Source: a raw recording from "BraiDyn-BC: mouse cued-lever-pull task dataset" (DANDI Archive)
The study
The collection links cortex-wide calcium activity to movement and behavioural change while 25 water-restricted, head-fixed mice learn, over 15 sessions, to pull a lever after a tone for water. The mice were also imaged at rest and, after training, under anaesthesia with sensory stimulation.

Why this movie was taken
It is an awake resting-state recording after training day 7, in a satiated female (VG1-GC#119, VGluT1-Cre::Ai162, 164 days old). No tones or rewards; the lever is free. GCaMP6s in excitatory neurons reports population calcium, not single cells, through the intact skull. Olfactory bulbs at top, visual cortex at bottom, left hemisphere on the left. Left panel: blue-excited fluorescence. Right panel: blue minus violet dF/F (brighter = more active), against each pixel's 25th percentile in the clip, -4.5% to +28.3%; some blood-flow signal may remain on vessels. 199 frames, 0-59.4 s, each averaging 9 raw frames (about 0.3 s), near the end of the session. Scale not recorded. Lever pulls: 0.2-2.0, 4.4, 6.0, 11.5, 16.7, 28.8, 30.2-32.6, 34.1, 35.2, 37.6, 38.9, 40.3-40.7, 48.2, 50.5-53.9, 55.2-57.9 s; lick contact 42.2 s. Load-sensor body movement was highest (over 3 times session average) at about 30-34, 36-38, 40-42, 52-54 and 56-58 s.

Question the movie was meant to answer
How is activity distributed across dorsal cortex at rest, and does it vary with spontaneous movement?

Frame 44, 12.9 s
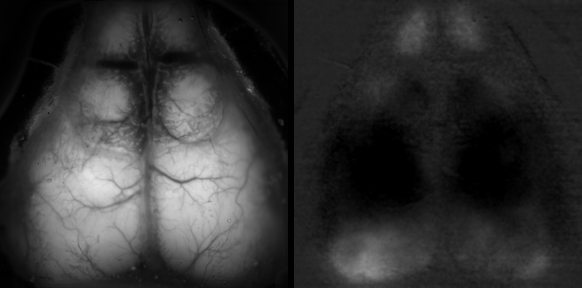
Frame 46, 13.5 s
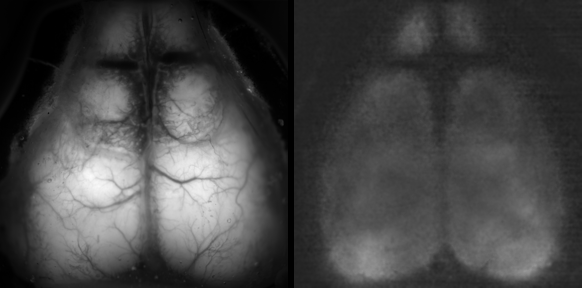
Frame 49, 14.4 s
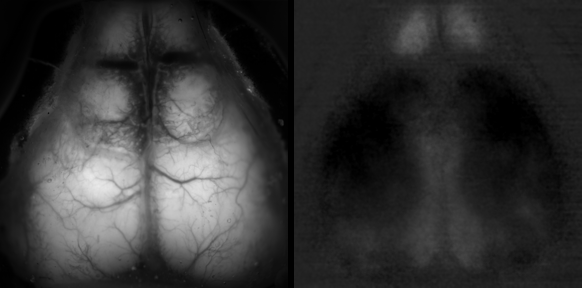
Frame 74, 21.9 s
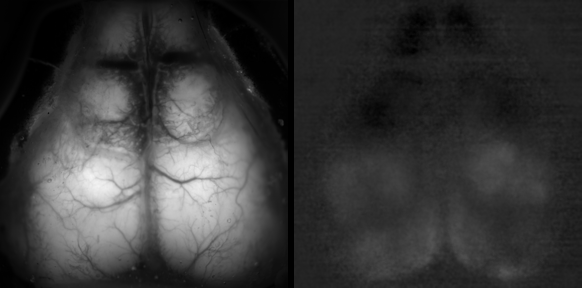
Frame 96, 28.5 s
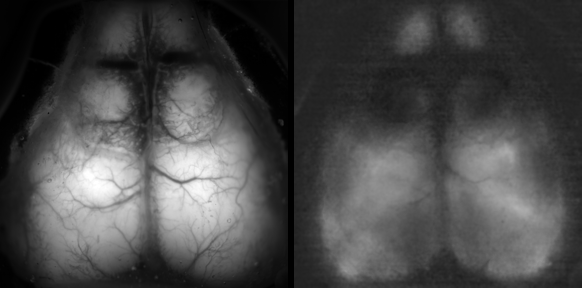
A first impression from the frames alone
Stereotyped, near mirror-symmetric frontal bursts recur with no link to measured movement. Compact patches of the same shape appear at 8.4, 15.0, 27.0, 49.2 and 49.5 s, often while central cortex and the bulbs are low. About half fall more than a second from any pull, and the frontal signal does not follow body movement. Candidates are jaw, tongue or whisker movement (unrecorded), a spontaneous premotor event, replay of the trained action, or brief epileptiform discharge, which is known in some GCaMP6 lines. The fixed shape and symmetry make a common generator likely, but that is inference.

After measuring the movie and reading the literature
Brief paired frontal flashes in resting mice
In clips from three resting mice, the left and right front sides of the brain flash together for about half a second every few seconds, a pattern rarely seen in three clips of mice doing a task; what causes the flashes is untested.

What decides the cause was not testable here: no face video, LFP, pupil or full-rate data. What is seen is this.

Two oblique patches at the front sides of the cortex, probably orofacial/premotor cortex (inferred; no atlas overlay), light up together in 5 of 5 named frames, which are four episodes. They reach 8-18% dF/F while central cortex stays near baseline. They are present in blue light alone and without image shift, so blood flow or motion is unlikely.

The first reader's account needs narrowing. The events belong to 27 graded peaks in a minute rather than five special ones. Shape is stereotyped in 4 of 5 frames. Symmetry is ordinary for this cortex (all-frame median 0.86). Raw frontal amplitude indeed does not follow body movement (r = -0.10), but frontal dominance does so inversely (r = -0.71). That inverse link may reflect central cortex rising with movement, because burst counts fall with movement in only 1 of 3 resting clips. Frontal signal also exceeds chance around pull onsets here (p = 0.005), though not in #130 (p = 0.97).

Both other resting mice show bilateral frontal bursts, larger and less isolated: central cortex rises with them. Narrow large bursts number 7, 7 and 18 in the three resting clips and 0, 0 and 0 in three task clips. The zero is too strict, since a visible event at 30.6 s in #119 day 4 merges into a lick transient and escapes the criterion; frames matching the pattern number 29, 20 and 28 at rest and 2, 9 and 3 in task. Only #119 was seen in both conditions, and they differ in thirst, tones and timing.

A quiet-wake or drowsy pattern is my preferred reading (0.42), ahead of small orofacial movements (0.30) and interictal-like discharge (0.20). The last deserves a real check: the nearest paper opened, PMC5604087, describes flashes with the same place, symmetry and approximate rate, and #125 favours two amplitude classes. Against it, 2 of 3 resting clips show none.

Processing could affect the picture. Averaging nine raw frames blurs widths and may hide a separate class; the 25th-percentile baseline and black clipping (0.46% of values) set the apparent darkness of central cortex; dim lateral pixels may inflate dF/F. None would create paired, brief patches. These are also single one-minute excerpts of longer sessions.

The parts of the source paper that I read do not report this. New at most: its description in this line, and the rest-task contrast.

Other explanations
1. Small orofacial movement (jaw, tongue, whisker) with little body motion. Probability 0.30; may coexist with quiet waking. FOR: AL rises with lick bouts in 3 of 3 task clips; ALM mouth field lies 2.5 mm anterior, 1.8 mm lateral. AGAINST: lick-linked transients are slower and include central cortex; the single lick contact (42.2 s) has no burst. Deciding test not run: face alignment. Face video with tongue and jaw keypoints exists for 23 of 24 day-7 resting sessions, so 'unrecorded' is probably wrong for this clip.

2. Interictal-like discharge of a GCaMP line. Probability 0.20. FOR: published events are brief, over 10% dF/F, about 0.1-0.5 Hz, nearly always bilateral and largest anterolaterally; resting bursts here share these features, peak prominences reach 22, 34 and 45%, and #125 favours two amplitude classes (BIC +13.8). AGAINST: no second class in 2 of 3 resting clips (BIC -6.5, -3.1); rarity in task; Slc17a7 drivers rarely affected (1/5 with Ai93, 0/7 with Ai95). Ai162 was not found in the passages read. 0.3 s averaging prevents the published width test; LFP not available.

3. Premotor event or replay of the pull. Probability 0.05. FOR: AL excess around pull onset in the main clip (p = 0.005). #119 day 15 also reaches p = 0.005, but after pulls and mixed with licking. AGAINST: #130 p = 0.97, #119 day 4 p = 0.34; #125 bursts most with no pull before 56.8 s.

4. Blood flow, motion or processing. Probability 0.03. Controls negative. AL pixels are dimmer than central ones (mean F about 11,400 against 31,200), so dF/F size may be inflated there.

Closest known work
NEAREST: PMC5604087 (opened; Aberrant Cortical Activity in GCaMP6 lines, 2017). Same: brief, bilateral, anterolateral-dominant flashes over 10% dF/F at similar rate. Differs: those form a distinct prominence-width class confirmed by LFP; here mostly graded, no LFP, another line (VGluT1-Cre::Ai162). Left as new: only the description in this line, and the rest-versus-task contrast in five mice... of which four carry the comparison through single 60 s clips.

PMC5648115 (opened; Wright 2017): bilateral motor coherence awake (r 0.95 in an example), and front-back anticorrelation with frontal-to-posterior delta waves under anaesthesia, altered when awake. Differs: no discrete awake frontal bursts in the passages read.

PMC5401891 (opened): slow-wave motifs from anaesthesia towards waking; slow waves also occur in resting wakefulness; window excluded very lateral and frontal areas.

PMC10255067 (opened): ALM mouth-field units at spontaneous licks; movement-aligned.

PMC9671502 (opened): wide-field signals change seconds before self-initiated pulls; not isolated bursts.

PMC10645427 (opened): cortical motifs linked to single-unit spiking; cites Mohajerani 2013 on spontaneous motifs, which I did not open.

PMC8285666, PMC6859494 (abstracts only): orofacial motor cortex in licking tasks.

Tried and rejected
My first claim that bursts are confined to still periods: narrowed, because counts support it in only 1 of 3 resting clips. 'Absent in task': narrowed to rare, because the width criterion missed a visible event. Symmetry as evidence of a common generator: rejected (all-frame median 0.86). Spatial ICA: maps mis-scaled, unused. Rhythm: weak power near 0.44-0.52 Hz, no oscillation claimed. Lead-lag with bulb, central, retrosplenial and visual ROIs: small, no sequence claimed. Searches 23, 26, 27, 30 and 31 were mostly off-topic, so absence from print is weakly tested.

